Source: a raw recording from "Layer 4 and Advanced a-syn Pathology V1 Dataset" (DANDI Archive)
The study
Alpha-synuclein preformed fibrils, which seed Lewy-like aggregates, were injected into mouse primary visual cortex (V1), and neuronal calcium was imaged there in vivo: in layer 4 at 3-6 months (Scnn1a-Cre:GCaMP8s mice) and at an advanced stage, 11-13 months (Thy1-jRGECO1a mice).

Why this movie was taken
It is one of many runs, visually stimulated or spontaneous, collected to follow V1 activity. This is a live Thy1-jRGECO1a mouse 13 months after injection; the file does not say whether it got fibrils or was a control. The run is labelled DG, read as drifting gratings; stimulus times are not stored. Two-photon imaging of jRGECO1a, a red calcium indicator in excitatory neurons: it brightens when they fire and does not label aggregates. Left: fluorescence, fixed contrast. Right: same field, dF/F above each pixel's 30th percentile in this clip, 0% (black) to +24% (white); fine speckle is noise, embossed edges are tissue motion. The clip covers 0-59.6 s in 150 frames, 0.4 s apart, each averaging 4 raw frames (148-747 of 1500, 10 Hz). Frames were rigidly aligned (largest shift 2 px) and smoothed in time and space, so brief events are blurred. Bleaching is uncorrected. Spatial scale and depth are not given; orientation may be rotated or mirrored. The clip was not chosen for its content and may be uneventful.

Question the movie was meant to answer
Does jRGECO1a fluorescence change during this visual stimulation run and, if so, where, when, and in single spots or across the field?

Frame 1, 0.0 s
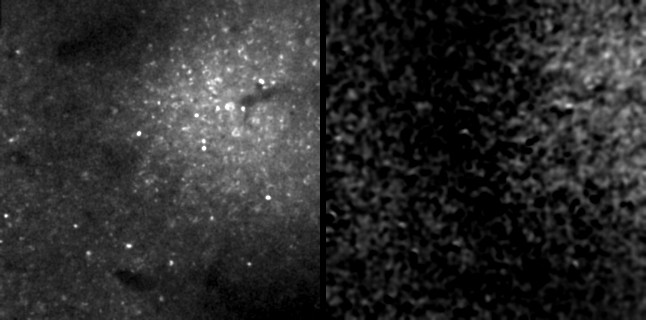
This is the primary visual cortex of a living mouse, where excitatory neurons carry jRGECO1a in their cell bodies and in the neuropil, the mesh of dendrites and axons between them. Spikes open voltage-gated calcium channels, and calcium binding brightens the indicator within tens of milliseconds, with a slower decay. In healthy V1, gratings drive orientation-tuned cells sparsely, while neuropil reports summed local activity. The run asks whether that responsiveness is visible 13 months after injection; aggregates are unlabelled and the treatment is unknown.

At the start, the tissue shows a brighter neuropil patch around a dark, branching shadow, probably a blood vessel, which excludes indicator. Few cell bodies stand out clearly. The scattered compact bright spots could be small processes, indicator trapped in lysosomes (known for jRGECO1a) or age-related lipofuscin, so brightness alone does not mark them as active.

The neuropil around and beyond the vessel already sits modestly above its own baseline, as a diffuse cloud rather than separate cells, while most other tissue is near baseline. This could be shared local activity, but a slight focus shift or early bleaching could mimic it. The paired bright and dark edges beside the vessel suggest tissue movement, not firing.

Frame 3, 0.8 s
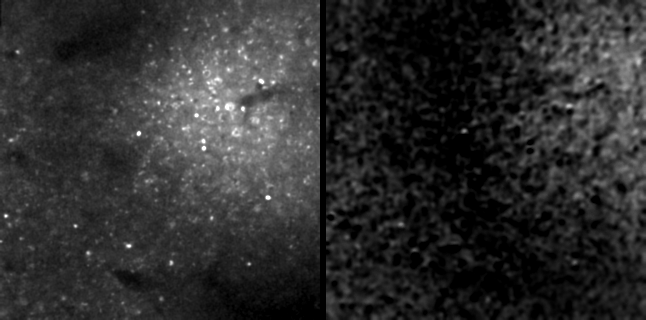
V1 neuropil holds steady over this interval: the tissue around and beyond the vessel stays about as far above its own baseline at 0.8 s as at the start, and no cell body lights up on its own. In Thy1-jRGECO1a mice the indicator's half-decay in V1 neurons is only about 110–180 ms (PMC6181368), so a bout of activity that ended before the clip should already have cleared. A signal that does not fall therefore needs continuing input to many dendrites and axons, or it is not a calcium transient at all. A slow change of focus, or bleaching that makes the opening frames read high against the whole clip, would do the same and is the simpler reading. The coarser speckle in the first frame is noise, not extra activity.

The paired bright and dark edge beside the vessel persists at the same place, which suits a small tissue offset rather than a firing cell. With no stimulus times, this steady level cannot be tied to any grating.

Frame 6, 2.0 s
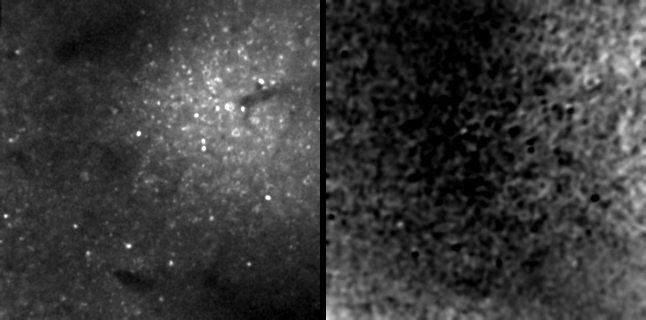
Neuropil calcium probably rises across much of this patch of V1, as many dendrites and axons become active together. The gain is slight at 1.2 s, then clear by 1.6 and 2.0 s. It is strongest in the tissue beyond the vessel and along the opposite, dimmer margin, while the middle of the field stays near baseline. A rise over about a second suits summed, loosely synchronous input, from a grating or a spontaneous cortical state change. Faint rings emerge within the haze and could outline cell bodies, but no soma clearly brightens on its own.

Other explanations remain. Several compact bright spots read below their own baseline, one more sharply as the surrounding tissue brightens, which suggests a small focus shift. Stray light would also inflate the fractional change in dim tissue. Steady bleaching cannot produce a rise of this kind.

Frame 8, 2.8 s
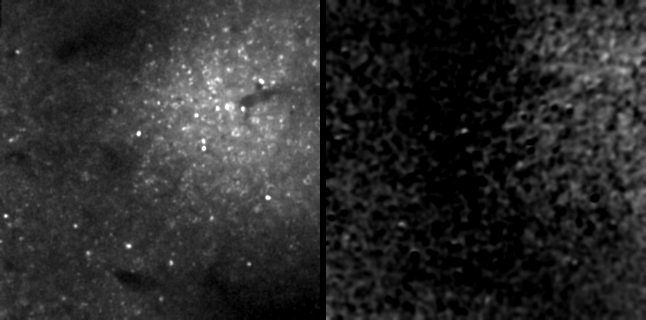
The neuropil calcium signal probably falls back across this patch of V1 after its brief rise, a transient lasting roughly two seconds. The haze fades in step at 2.4 and 2.8 s. Tissue along the dimmer margin returns almost to baseline, while neuropil around and beyond the vessel stays modestly raised. Calcium clearance as shared input wanes would produce such a smooth decline, and the residue could mean that local activity there lasts longer. The faint rings dissolve with the haze, and no soma stays lit or fires alone, so they give no firm evidence of active cell bodies.

The near-complete loss at the dim margin, where indicator signal is weakest, would also suit a brief change in stray light. Tissue movement contributes too: thin bright edges now border several stable compact spots, while the spot that fell furthest below its baseline remains low. Without stimulus times, the pulse could be grating-driven or spontaneous.

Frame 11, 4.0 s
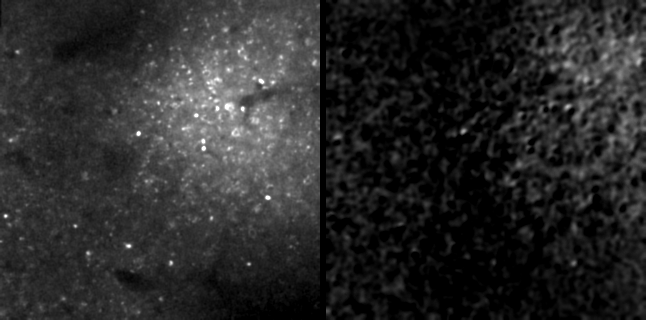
Neuropil calcium settles after the pulse rather than rising again. The tissue around and beyond the vessel stays modestly above its baseline from 2.8 to 4.0 s and fades only slightly, while the middle of the field and the dimmer margin stay close to theirs. jRGECO1a normally decays within about a second, so a lingering signal from the pulse alone should have dropped more. Continuing low-level input to this patch could hold it up. However, the same region has been raised since the clip began, so a slow focus offset or gradual bleaching is at least as likely, which weakens my earlier suggestion that local activity simply lasts longer there.

Several compact spots near the vessel now carry bright and dark sides facing the same way, clearest from 3.2 s. That shared direction indicates a small sideways tissue shift, not calcium entry. No cell body brightens as a whole, so these frames give no evidence of individual neurons responding.

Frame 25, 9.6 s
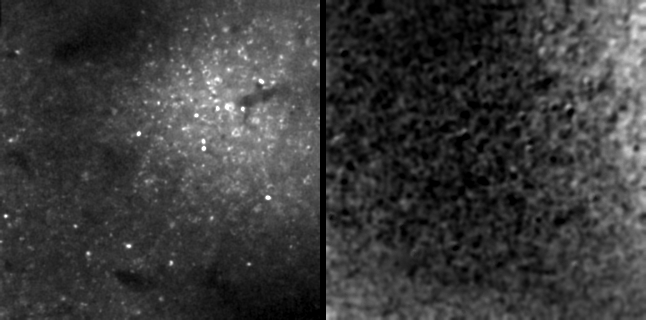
Neuropil calcium probably pulses twice more, pointing to repeated, shared drive to this patch of V1. One rise is under way by 5.6 s, peaks near 6.0 s, and is largely gone by 7.2 s. The tissue then stays quiet until a sharper rise between 9.2 and 9.6 s, strongest at the edge beyond the vessel and along the dim margin. With the pulse near 2.0 s, the spacing is roughly 4 s, which would suit repeated gratings, but three pulses without stimulus times cannot exclude spontaneous cortical waves.

The edge-weighted pattern also fits light leaking from the stimulus screen. The dark shadow far from the vessel does not brighten selectively, which argues against a uniform leak but not an uneven one. Between pulses, the residue around the vessel keeps fading slowly, favouring bleaching or focus drift over continuing input. Compact spots keep their paired edges, and no soma clearly fires alone.

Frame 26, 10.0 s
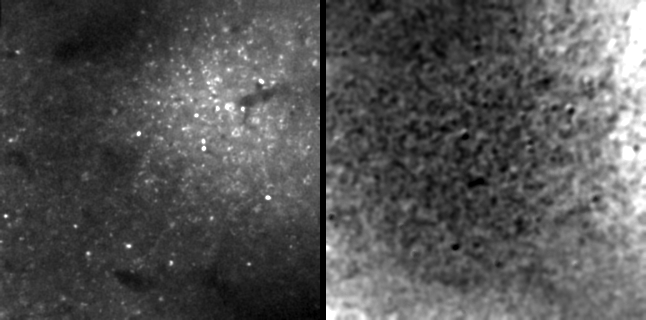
The strongest fluorescence rise so far reaches its highest level at 10.0 s, about 10% above the field's quiet level, and many dendrites and axons in this part of V1 are probably being driven together. Neuropil at the edge beyond the vessel passes the +24% display limit, as does the far end of the dim margin, while the middle gains less. In other work, V1 neuropil responds reliably to gratings and is highly correlated across at least 200 µm (PMC5519560), which suits so broad a rise.

The pulse respects the tissue. The vessel gains only about 60% as much as the neuropil around it, close to its share of resting brightness, so most of the added light comes from labelled tissue; stray screen light added evenly to the image would brighten the vessel just as much. A weaker even leak, or out-of-focus fluorescence at the field's edges, could still contribute.

One compact patch in the tissue beyond the vessel, hidden by saturation in the change display, rises nearly 40% in fluorescence against about 15% around it. It has no paired dark edge, so one cell body or process probably fires within the shared pulse. A compact spot nearby stays low, as lysosomal indicator or lipofuscin would.

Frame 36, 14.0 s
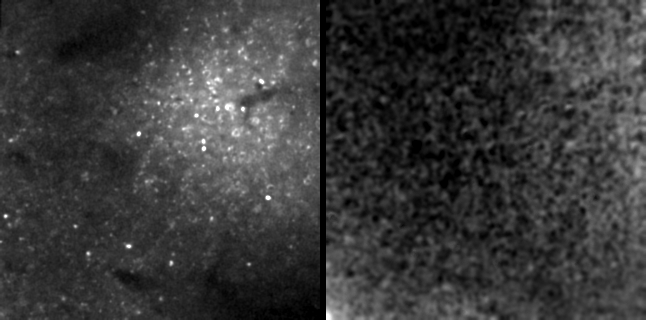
The shared fluorescence pulse ends quickly, and another is starting, so whatever drives this patch of V1 recurs about every 4 s. The field-wide rise at 10.0 s has largely gone by 10.8 s, leaving only a modest residue around and beyond the vessel. The compact patch that rose beyond the vessel falls with it. The tissue stays quiet to 12.8 s, then brightens faintly at 13.2 s and clearly by 14.0 s. With rises near 2, 6 and 10 s, this regularity favours stimulus timing over spontaneous waves.

The quick fall does not argue against calcium. In Thy1-jRGECO1a mice the half-decay in V1 neurons is about 110–180 ms (PMC6181368), so neuropil calcium can clear within 0.8 s once input stops. Light would end as fast, so timing alone cannot separate the two. The new rise is strongest in the dim corner rather than beyond the vessel, where the pulse at 10 s was strongest; that change of balance suits different neuropil being recruited better than a fixed light leak.

A small patch near the edge beyond the vessel brightens slightly at 12.8–13.2 s, but is too faint to call a responding cell. Paired edges, strongest around 11–12 s, soften by 14.0 s, consistent with tissue settling back.

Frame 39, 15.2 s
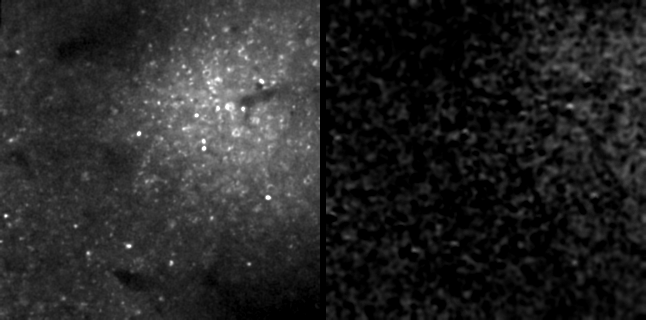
The fourth shared pulse ends here, and its slower decline is compatible with calcium being cleared from many dendrites and axons as input tapers. The neuropil signal is largely held from 14.0 to 14.4 s, weakens across the field by 14.8 s, and is near baseline by 15.2 s except for the familiar residue around and beyond the vessel. The indicator can follow changes faster than this, so the gradual fall probably reflects the drive itself: input that is less synchronous, or that ends less sharply, than in the pulse at 10 s.

The pulse is also less than half as large as the one at 10 s. Unequal responses could arise if successive gratings differed in direction and drove different tuned populations, but changing screen light could vary too. The far corner of the dim margin, brightest at 14.0 s, loses its excess by 14.8 s along with the rest of the field. No soma stays bright as the haze clears, so individual responding neurons are not detected in this pulse.

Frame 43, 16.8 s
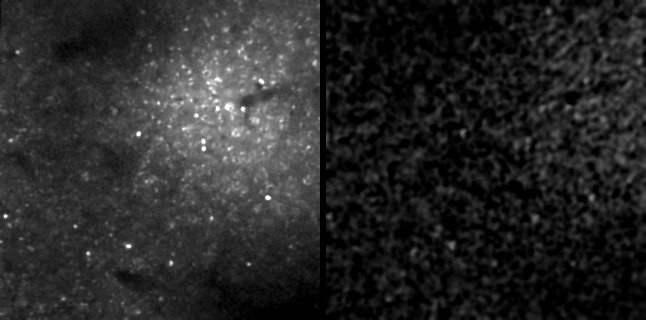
This patch of V1 is mostly in the quiet phase between shared pulses, with no sign of a new strong neuropil response. The tissue reaches its lowest level at 15.6 s, then lifts slightly across most of the field by 16.4 s and holds near that level at 16.8 s. A small increase in background synaptic activity could do this, but so could a slight focus change. It is much weaker than the pulses, and comes earlier than the roughly 18 s their spacing would predict.

The residue around and beyond the vessel does not fade further and is, if anything, a little stronger by 16.4 s, so bleaching alone no longer explains it; focus drift or low ongoing input remains possible.

The tissue also seems to be shifting. A bright edge on a compact spot beside the vessel weakens after 16.0 s as a dark patch next to it grows, and by 16.8 s several distant compact spots carry bright edges on the same side. These are displaced stable structures, not firing somata.

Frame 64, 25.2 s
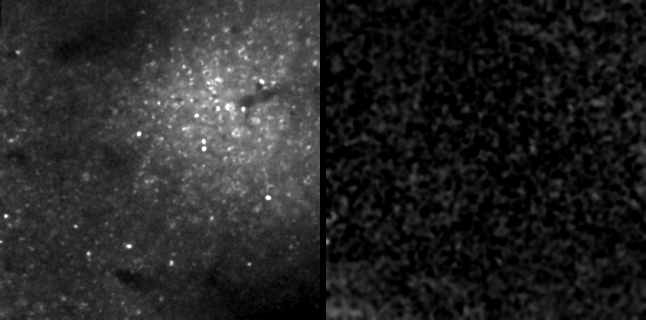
This patch of V1 gives its strongest shared fluorescence pulse so far, followed by a weaker one, on the same roughly 4 s schedule. The first builds from 17.2 s, peaks at 18.0 s about 11% above the quiet level and is gone by 18.8 s. The second brightens by 21.6 s, peaks at 22.0 s at less than half that size and is largely dim by 22.8–23.2 s. A faint rise along the dim margin by 25.2 s may begin the next.

At 18.0 s the dim tissue farthest from that margin gains nearly twice what it gained at 10 s, while the margin gains the same. The vessel again gains only about two thirds as much as its surroundings. A shifting regional pattern that spares the vessel favours neuropil calcium, driven through partly different inputs each time, over a fixed light leak. The preference for the field's edges remains unexplained, and out-of-focus fluorescence could contribute.

The residue around and beyond the vessel has almost gone after 23.2 s, as have the paired edges; slow bleaching or focus drift explains it better than sustained input. A small round patch near the compact spots brightens at 21.2–21.6 s, before the haze peaks, but is too faint to distinguish from noise.

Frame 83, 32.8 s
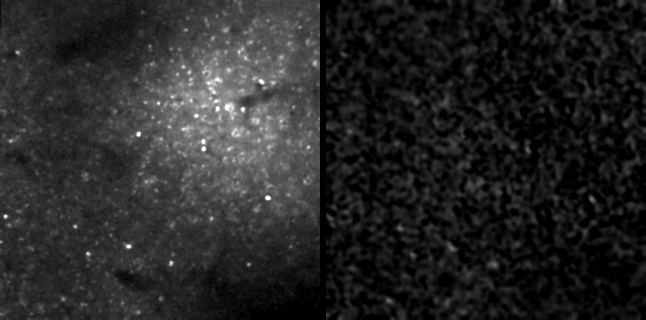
This patch of V1 goes through two more shared pulses, still on the roughly 4 s schedule, so the repeating drive continues past the middle of the clip. One peaks at 26.0 s at about 4% above the quiet level. After a lull at 28.8–29.2 s, the other brightens first along the margins at 29.6 s, peaks at 30.0–30.4 s at about 6% and is nearly dim by 31.2 s. Its slower fall could be calcium clearing after less synchronous input. Both rises again favour opposite field edges over the densely labelled vessel-side tissue. Grating-driven neuropil remains the likelier source given how earlier pulses spared the vessel, but some stray or out-of-focus light is not excluded.

By 32.8 s a faint lift spans mainly the middle of the field, while tissue around the vessel stays near or below baseline. This differs from the pulse pattern, so low-level neuropil activity or a small focus change is possible.

One compact spot in the dimmer tissue stays raised from about 29.6 to 32.4 s, outlasting the haze. Its neighbours carry one-sided bright edges, so tissue displacement probably explains it better than firing.

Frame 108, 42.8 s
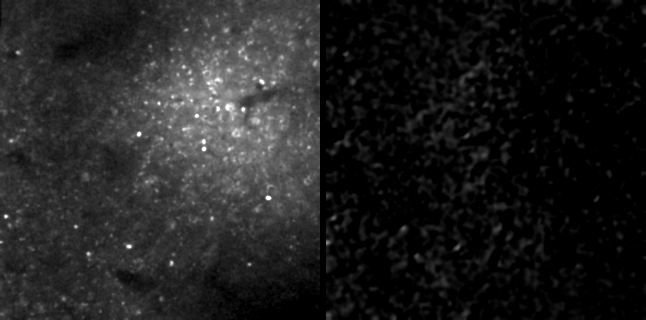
This patch of V1 goes through three more shared pulses on the roughly 4 s schedule, and they differ in shape. The neuropil signal climbs slowly to 34.0 s, at about 4%, as gradually recruited input would make it. The pulses at 38.0 and 42.0 s, about 3% and 6%, rise and end more abruptly. The last brightens at the margins by 41.6 s, peaks at 42.0 s and has lost nearly all of its excess by 42.8 s. Such a fall is within the 110–180 ms half-decay reported for Thy1-jRGECO1a neurons (PMC6181368), so it fits calcium as well as it fits light. A weaker lift near 40.4 s falls between scheduled pulses and comes as the tissue shifts, so displacement or low-level activity could explain it.

Vessel-side neuropil, raised at the start of the clip, now lies mostly below its baseline between pulses, while tissue farther away stays slightly above. The vessel shadow keeps its contrast, so bleaching or a slow loss of brightness is easier to defend than a clear change of focal depth or vessel width; reduced firing is not needed to explain it.

Compact spots keep one-sided bright edges whose direction changes between 39.2 and 42.4 s, indicating tissue displacement. No soma clearly responds alone.

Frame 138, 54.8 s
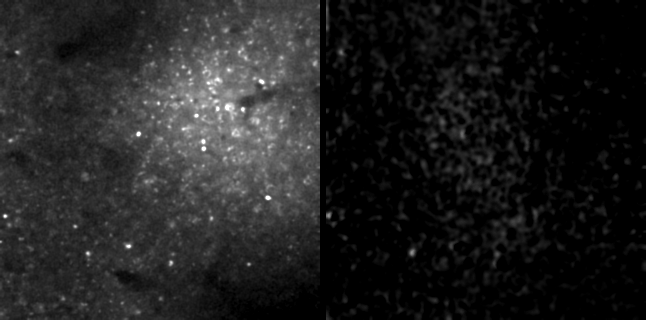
The shared pulses recur at 46.0 and 50.0 s, each about 5% above the quiet level, and then V1 neuropil goes through a slower rise in place of the next one. The two pulses are now strongest along the dim margin, with the edge beyond the vessel gaining less than in the early pulses, so the regional balance of the drive or of the signal has shifted. After 51.2 s the tissue lifts by 52.0 s, stays about 2–3% raised to 53.6 s and fades by 54.4–54.8 s, leaving a weak residue mainly in the middle. This lift is broad rather than edge-weighted and largely spares the tissue around and beyond the vessel. Around 54.0 s, when a pulse was due, the dim margin shows only a faint bump.

Movement is a strong rival explanation. Compact spots gain bright and dark sides from 52.4 s, then the tissue jumps back past its resting position by 53.6 s, so a focus change could lift the haze. If the mouse moved, activity could also have risen: in other studies, locomotion increases visual responses of V1 pyramidal neurons (PMC5030095). The slow time course alone does not identify calcium, since Thy1-jRGECO1a also follows faster pulses. The arc-shaped brightenings follow tissue edges, and no soma responds alone.

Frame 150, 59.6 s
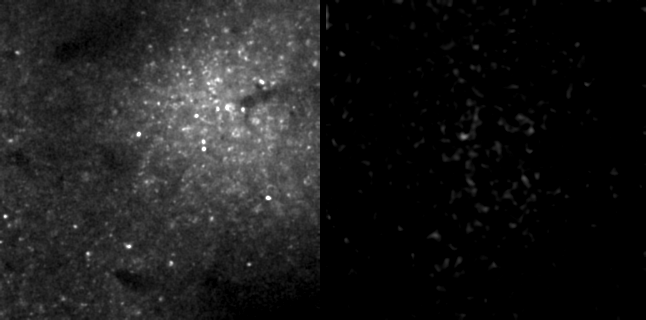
The last shared pulse in this patch of V1 returns the field to its roughly 4 s rhythm after the slower rise. From 54.8 to 57.2 s the neuropil holds a weak residue through the middle of the field. At 57.6–58.0 s the tissue brightens broadly by about 4%, most along the dim margin and least in the middle and around the vessel. By 58.8 s it has fallen below its level before the pulse, and it stays low at 59.6 s. That low level is close to the floor reached between the pulses at 42 and 50 s, so it mainly shows the residue being lost as well; it identifies neither a stray-light switch-off nor suppressed activity. Neuropil calcium remains a plausible source, with some added light not excluded.

A tiny signal persists from 54.8 to 59.6 s, but it sits on one side of a stable compact spot, so displacement explains it better than a firing soma. Across the clip, fluorescence changes mainly in field-wide, repeated pulses. One compact patch beyond the vessel, at 10 s, is the only good candidate for a single responding cell. Blurring and noise could hide sparse firing, so this does not show that the cells were silent or impaired.

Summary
In V1, spiking and synaptic input raise calcium in excitatory neurons, and jRGECO1a reports it from cell bodies and from neuropil, the mesh of dendrites and axons. Here the whole patch brightened together about every 4 s, at 2, 6, 10 and 14 s and on to 50 s, then again at 58 s; the pulse due near 54 s was almost absent. Pulses at 10 and 18 s reached about 10–11% above the quiet level, the others about 3–6%. All favoured the field's edges and dim margin. They are probably largely neuropil calcium: the vessel gained only about 70% as much as its surroundings, the regional balance changed from pulse to pulse, and the quick falls suit the 110–180 ms half-decay of Thy1-jRGECO1a neurons (PMC6181368). Light added evenly to the image would not spare the vessel, though a smaller leak or out-of-focus fluorescence could contribute and the edge preference is unexplained. A slower, broader rise at 52–54 s coincided with tissue movement. Neuropil around and beyond the vessel started raised and faded, probably through bleaching or drift. One compact patch beyond the vessel brightened on its own at 10 s.

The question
The movie answers this partly. Fluorescence does change, mainly across the field: rises recur roughly every 4 s, as at 10.0, 18.0, 22.0, 30.0, 42.0 and 58.0 s, and are strongest toward the field's edges. The kymograph shows this rhythm at one edge. A 4–8 s rhythm also appears in another grating-labelled run of this mouse and in one of another mouse, but not in this mouse's spontaneous run, which supports stimulus timing; without stimulus times that stays an inference. In single spots there is one good candidate: a patch beyond the vessel rose nearly 40% at 10.0 s, against about 15% around it, for about a second. Most other small bright marks are displaced stable structures. The spontaneous run of this mouse shows many clear single-cell transients, so their scarcity here is real for this minute, but blurring could hide weak ones. The movie cannot show whether neurons responded normally, nor anything about fibril effects.

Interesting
1. The 52–54 s rise took the place of the pulse due near 54 s. It could be arousal- or locomotion-linked activity; locomotion increases visual responses of V1 pyramidal neurons (PMC5030095). Confidence is low, because the tissue jumped during it. Running and pupil records, plus a calcium-independent reference label, would separate activity from movement.

2. The pulses were unequal in size and pattern: those at 10 and 18 s were more than twice the one at 14 s, and the strongest region moved from the edge beyond the vessel to the dim margin in later pulses. Differently tuned inputs could respond to different grating directions, although slow fading beyond the vessel may add to the shift. Aligning repeated trials to the stimulus log would test tuning; recording with the laser off would measure any leaked light.

3. Compact bright spots gained no more than their surroundings in the pulses, although about 1.6 times as bright at rest, so they hardly report calcium. jRGECO1a puncta in V1 neurons co-localise with a lysosomal marker (PMC4846379), which makes trapped indicator likely, with age-related lipofuscin the alternative. Emission spectra, imaging in unlabelled littermates and LAMP1 staining would test this.

